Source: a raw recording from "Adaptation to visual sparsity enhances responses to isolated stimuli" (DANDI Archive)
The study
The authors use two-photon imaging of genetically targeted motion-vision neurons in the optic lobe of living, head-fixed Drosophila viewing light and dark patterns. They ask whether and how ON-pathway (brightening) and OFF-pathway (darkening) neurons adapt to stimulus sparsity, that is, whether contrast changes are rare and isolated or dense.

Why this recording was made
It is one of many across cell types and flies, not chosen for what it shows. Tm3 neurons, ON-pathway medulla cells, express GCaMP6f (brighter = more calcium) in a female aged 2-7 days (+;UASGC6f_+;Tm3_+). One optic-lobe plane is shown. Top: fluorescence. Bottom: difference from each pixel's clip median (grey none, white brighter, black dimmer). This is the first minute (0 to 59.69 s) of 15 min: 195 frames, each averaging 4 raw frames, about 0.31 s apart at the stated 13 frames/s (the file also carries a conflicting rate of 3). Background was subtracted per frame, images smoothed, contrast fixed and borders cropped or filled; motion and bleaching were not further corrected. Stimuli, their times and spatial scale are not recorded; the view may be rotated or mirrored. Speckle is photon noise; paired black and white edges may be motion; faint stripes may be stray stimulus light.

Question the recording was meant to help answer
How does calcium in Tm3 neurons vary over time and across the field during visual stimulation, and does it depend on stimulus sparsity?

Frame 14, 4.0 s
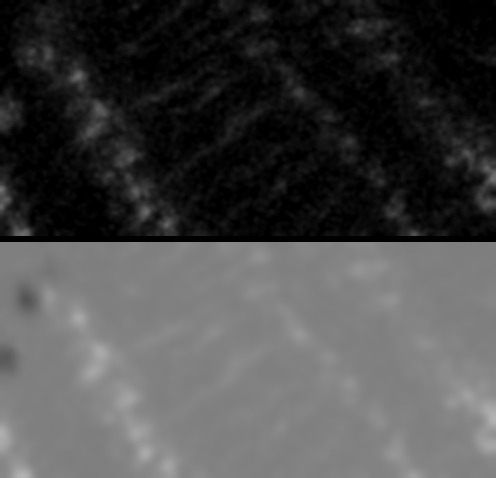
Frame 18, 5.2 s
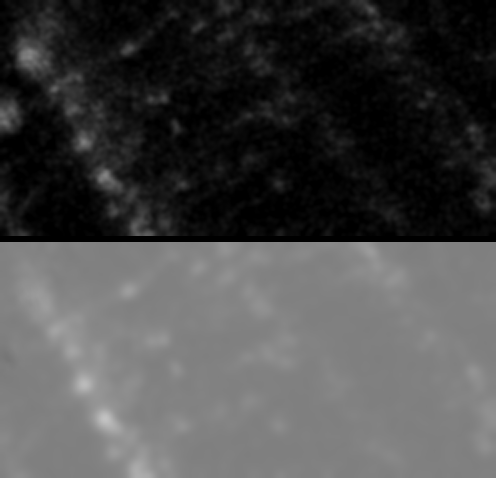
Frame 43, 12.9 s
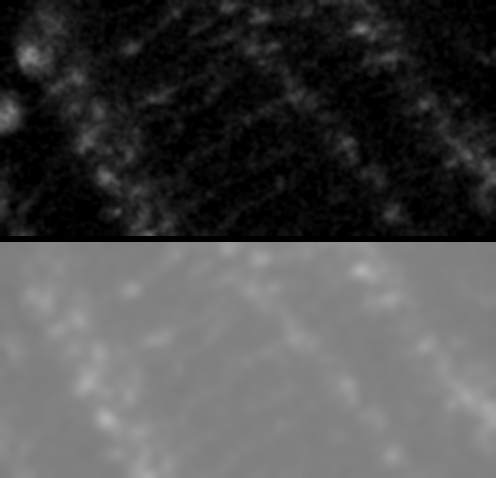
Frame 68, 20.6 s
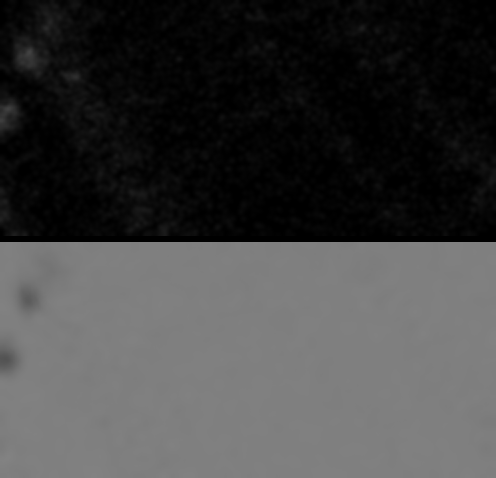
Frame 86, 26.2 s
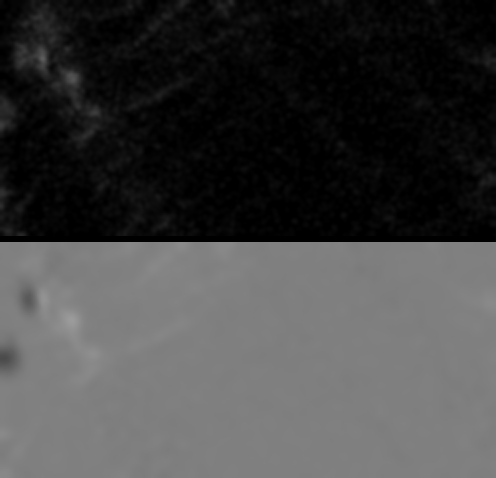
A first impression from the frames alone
Two sets of distal beads take turns in each response: inner beads early, soma-side beads late. Note 3 says the same beads return each time, but the sheets show two recurring patterns. In rising frames (4.0, 8.3, 10.2 s and again 40.3, 48.6 s), inner beads and thin fibres stand out. After the peak (4.9, 5.2, 6.8, 12.9, 15.1, 16.9, 41.5 s), different beads nearer the somata dominate and the fibres fade. The handover recurs in the field-wide train, so a moving edge need not cause it. It suggests two compartments or cell groups with different kinetics: for example sublayers with separate inputs, slower buffering, or delayed surround inhibition acting on only one set. It could also explain part of the distal brightening at 40.6-40.9 s that the notes assign to a sweep. Stimulus-locked tissue movement through the plane is the main alternative.

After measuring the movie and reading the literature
Edge beads outlast inner beads after a flash
In one fly's light-sensing Tm3 neurons, spots on the cell-body edge of the outermost layer, and some spots elsewhere, brighten with the others after each flash but fade about a third to half a second later, for a reason not yet settled because tissue movement was not ruled out.

When this fly sees a flash, the outermost visible Tm3 band does not fade as one. The test needed to settle why, a static marker against movement through the focal plane, is missing, and the indirect test is mostly against a purely neural reading.

What is seen is firm for this clip. Beads on the soma side keep their brightness longer in 6 of 6 cases, the inner distal beads in 0 of 6. The rim/inner ratio rises two- to threefold in 7 of 7 flashes and also rises in 4 of 4 later events; an inner-versus-inner null does not. "Taking turns" is too strong: both sets light together, and the rim peaks in the same frame or one later. Nor is the slow set only soma-side: 7 of 10 beads between the layers, 3 of 5 at the middle band's soma-side edge and 2 of 16 proximal beads behave alike.

Both sets end with a similar decay, so slower buffering is disfavoured. Removing one shared decay leaves more late drive in the rim in 7 of 7 flashes for all five decay values tried. This suggests longer input to the slow set, an inference.

Several measurements go against that reading. The change to the late pattern follows clock time across layers better than local activity in 3 of 4 later events, as movement would. Late frames shift by about a display pixel, and the somata jump 3-5 pixels near frames 128-130. The lag depends on wave direction, and the weak first event shows little handover. On the other side, in frames 91-92 the fibre zone is late while the proximal band is early, which a rigid plane shift would not give, and registration to the somata leaves the effect. I put two differently driven sets of elements at about one half and movement through the plane at about 0.3.

Whether the slow beads are a Tm3 sublayer, other labelled cells or entering neurites is untested. Averaging four frames limits timing to 0.31 s but treats both sets alike; no bead saturates.

Replication is lacking: 0 of 4 opened movies show the rim, though none was an adequate test. The source's abstract does not mention it; its full text was not found. The nearest paper opened, PMC5342825, compares Tm3 arbors layer by layer and cites Yang et al. 2016 for calcium differing between arbors. What is left as new is a timing split inside the outer layer, seen in one fly.

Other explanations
1) Stimulus-locked movement through the plane, rigid or tilted (about 0.3). For: every layer changes pattern; the switch follows clock time in 3 of 4 events; late frames shift 0.5-1.3 display px in most regions, and 0.5-0.75 px when only fast pixels are used; both somata jump about 3-5 px in y around frames 128-130; the baseline matches the early pattern best after a 1.5 by 3 px shift. Against: in frames 91-92 the fibre zone is late (0.75-0.99) while the proximal band is early (0.17, 0.12), hard for a rigid shift; in the train the somata cycle by only about 1 px peak to peak in y.
2) In-plane jitter or the authors' alignment (about 0.03): quiet jitter is about 1 display px; soma registration leaves the effect.
3) Out-of-focus soma light (about 0.04): after frame 159 somata stay above 0.8 when the rim is near 0.2.
4) Slower buffering or extrusion (about 0.04): tails are similar, although a one-exponential filter also fits the rim fairly well (R2 0.93-0.997).
5) Visual position or edge timing alone (about 0.07): explains direction dependence, not the field-wide train.
6) Added OFF response: cannot be separated at 0.31 s; no distinct second peak.

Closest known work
PMC5342825 (FlpStop), opened at its Tm3 sections, is the nearest paper opened. Same: GCaMP6f in Tm3 (R13E12 driver), light flashes, cell body and M1, M5, M8, M10 arbors imaged separately; it states, citing Yang et al. 2016, that Tm3 calcium is non-uniform across arbors. Differs: 25 ms flashes, one trace per arbor layer, peak amplitudes compared. Left as new: a timing split between beads inside the outer layer, not reported in the passages read. Yang et al. 2016 was not opened and may show related timing.
PMC5435463 (Tm3 passages): wiring, and a cited ~15 ms Mi1/Tm3 peak difference between cell types.
PMC13211874: no match for Tm3.

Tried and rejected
- Strict alternation: rejected, both sets are bright together.
- Single exponential slow filter: fits fairly (R2 0.93-0.997) but its constant varies 0.55-1.49 frames and tails are similar; disfavoured, not excluded.
- In-plane movement: soma registration.
- Soma bleed: soma traces.
- Global plane shift: supported by clock alignment in 3 of 4 events and opposed in 1 of 4; NOT rejected.
- Tail fits on train flashes were unstable and not used.
- Baseline as static reference: needs a 1.5-3 px shift, not usable.
- Processing: 4-frame averaging limits timing to 0.31 s and mixes phases but acts equally on both sets; 1 px smoothing and 8-bit display (gamma inverted) cannot reorder beads and no bead saturates; background subtraction is uniform per frame. A single plane cannot show axial motion, the projection limit that matters. The clip is the first minute only.

